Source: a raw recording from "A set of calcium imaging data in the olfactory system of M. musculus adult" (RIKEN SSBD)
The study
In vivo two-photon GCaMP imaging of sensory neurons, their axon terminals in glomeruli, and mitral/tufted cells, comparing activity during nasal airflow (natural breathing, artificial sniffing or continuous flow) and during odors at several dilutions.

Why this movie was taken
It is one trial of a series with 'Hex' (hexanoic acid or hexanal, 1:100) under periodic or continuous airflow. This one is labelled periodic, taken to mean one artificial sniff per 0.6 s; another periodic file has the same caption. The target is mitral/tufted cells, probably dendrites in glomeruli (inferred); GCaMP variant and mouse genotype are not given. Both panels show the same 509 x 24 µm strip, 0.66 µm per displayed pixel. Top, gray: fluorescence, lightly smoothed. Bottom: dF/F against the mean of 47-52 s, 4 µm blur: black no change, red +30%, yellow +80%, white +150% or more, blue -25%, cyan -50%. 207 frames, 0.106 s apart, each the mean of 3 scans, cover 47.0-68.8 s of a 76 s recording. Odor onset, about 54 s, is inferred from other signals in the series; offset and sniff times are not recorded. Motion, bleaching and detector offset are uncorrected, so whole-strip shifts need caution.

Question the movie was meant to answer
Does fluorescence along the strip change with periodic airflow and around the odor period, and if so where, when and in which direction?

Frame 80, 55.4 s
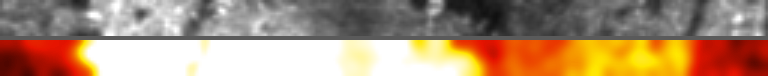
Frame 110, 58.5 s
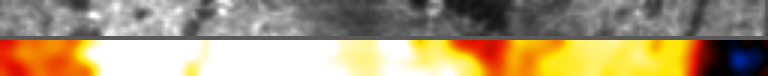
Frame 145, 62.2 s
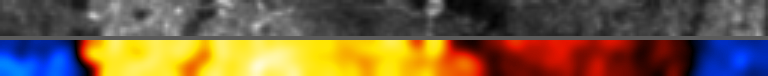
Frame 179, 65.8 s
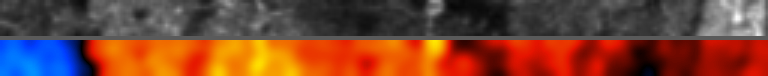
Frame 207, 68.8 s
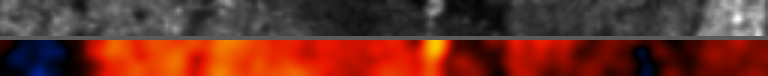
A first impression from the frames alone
After odor, airflow-locked pulses are several times larger than before odor and stop shrinking. Seen: before odor this tissue swings only about 5-15% per sniff. After the plateau collapses near 60.7-61.3 s, it pulses to 75-105%, then about 45-75% from 64 s to the end, with troughs near baseline. The kymograph, taken at the edge of this tissue, shows regular pulses every 0.6 s to the last frame. From the notes: the second periodic trial repeats this and the continuous-flow trials do not. Inference: a short odor may leave these dendrites or their axons more responsive to airflow (raised release, reduced presynaptic inhibition, receptor-neuron sensitization). Residual odor swept in with each sniff is the main rival, but simple washout should keep shrinking the pulses.

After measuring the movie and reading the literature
Late airflow-locked pulses linger after an odor ends
In both of two trials in one recorded strip of a mouse's smell center, the odor-responsive middle tissue kept pulsing with each artificial sniff at about twice its earlier size after the odor ended, but up to a tenth of a second late relative to neighboring tissue; leftover odor is the simplest explanation, and it was not tested.

Odor at the nose was not recorded, and no file here can show that the air after the odor was clean. What follows therefore establishes a pattern, not its cause.

Glomeruli of the olfactory bulb can follow airflow even without odor. In this strip the middle tissue pulses weakly with each 0.6-s artificial sniff, responds strongly to hexanoic acid or hexanal, and after the odor response collapses near 61 s goes on pulsing with larger swings. In 18 of 18 middle blocks, in 2 of 2 periodic trials, these late pulses are 1.9-2.8 times their earlier size. They show no significant decline over seven cycles, though neighboring right tissue, less enlarged, does shrink.

The first reader took this as a stronger response to air. Timing argues against simple gain in the middle tissue: all 18 blocks are also late, by 69-88 ms in one trial and 39-59 ms in the other, while all 9 right blocks are slightly early. The middle-to-right lag moves from -21 to +79 ms and from -10 to +79 ms. Sampling and averaging do not create this: a simulated 80-ms change is recovered as 80 ms, and comparing the two halves of the pre-odor period gives at most 22 ms. Slow indicator decay does not explain it either, since larger pulses during odor are early.

The simplest account is a second, delayed drive from residual odor swept in with each flow pulse. Lag is smallest while pulses are largest, as expected if weaker odor acts later; weaker glomerular responses are reported to come later (PMC12236928). Several measurements do not help. The added pulse follows the odor map across the strip, but within the middle it fits the airflow map equally well, and within the right it fits only the airflow map, where a gain change remains open. Continuous-flow trials keep less excess in the middle, yet trial 33 keeps up to half of the periodic excess in one segment, and other tissue also differs between flow modes. The lack of decay is unexplained without recovery from adaptation or inhibition, though 5 s is short.

A lasting neural or receptor-neuron after-state remains possible, about one in five. The nearest paper opened, PMC13066794, reports persistent post-odor activity in mouse glomeruli, but with patterns inverted relative to the odor response. What I did not find in print is the combination of larger and later pulses in one territory beside earlier ones in the next. The likely source paper could not be opened and two searches were refused, so that check is incomplete. The sample is two trials of one strip. A photoionization record at the nose, or clean air through a separate line, would decide.

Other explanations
1. Persistent neural or receptor-neuron state adding a late component to each sniff. For: restricted to middle tissue, plateau for 5 s, regrowth. Against: smaller mean excess in continuous flow, though it may need pulses. About 25%.
2. Sensitized airflow response as simple gain (the reader's view). For: right tissue enlarges 1.1-1.7x without delay and in proportion to its airflow pulse; within the middle the added part matches the airflow map as well as the odor map. Against, in the middle: 18/18 blocks late in both trials; gain alone leaves about half to three quarters of the amplitude unexplained. About 10% for the middle tissue; open for the right.
3. Changed sniff timing or strength. For: right and end tissue slightly early. Against: opposite timing shifts at sharp borders, end amplitude about 0.9x. About 4%.
4. GCaMP nonlinearity or slow decay. For: middle troughs are raised. Against: during odor, at higher fluorescence, the same blocks are early, not late (-48 to -4 ms). About 4% alone; may inflate size.
5. Motion, focus, saturation, averaging or display. Against: checks. Under 2%.

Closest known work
Nearest paper opened: PMC13066794 (2026; passages). Same: odor-specific mitral/tufted glomerular activity outlasts the odor in mouse. Differs: its OFF patterns are inverted relative to ON, whereas the middle residue here has the same sign as the odor response; no imposed-flow pulse timing in the passages read. What is left as new: sniff-locked pulses that are larger AND later in one territory while neighbors are early.
- Patterson, Lagier and Carleton 2013 PNAS (odor afterimage): not openable (id tried from memory); known from its citation in a check.
- PMC4672005, passages opened: measures mitral/tufted latency against concentration, positive meaning delay at lower concentration. Bears on residual odor; not post-odor.
- PMC12236928, passages opened: weaker glomerular responses come later. Not post-odor.
- PMC13116878, passages opened: airflow-driven, glomerulus-specific activity; no post-odor pulse growth in passages read.
- PMC12506969, passages opened: cites airflow mechanosensation for phase coding; no post-odor pulse growth in passages read.
- PMC4585128, abstract only: habituation after prolonged odor, the opposite direction.

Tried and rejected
- A 1.667-Hz common clock gave false drift; replaced by one fitted to the pre-odor end territories.
- Cross-correlation drift during odor jumped by about 150 px because the brightness pattern changed; discarded.
- The odor-map correlation as proof of odor drive: withdrawn, since within territories it does not separate odor from airflow.
- Continuous trials as proof of flushing: weakened by trial 33 and by whole-strip differences.
- Pure gain (middle tissue) and a global timing shift: rejected.
- File 32 is not available. Searches on odor desorption and on post-odor phase were refused at the limit.

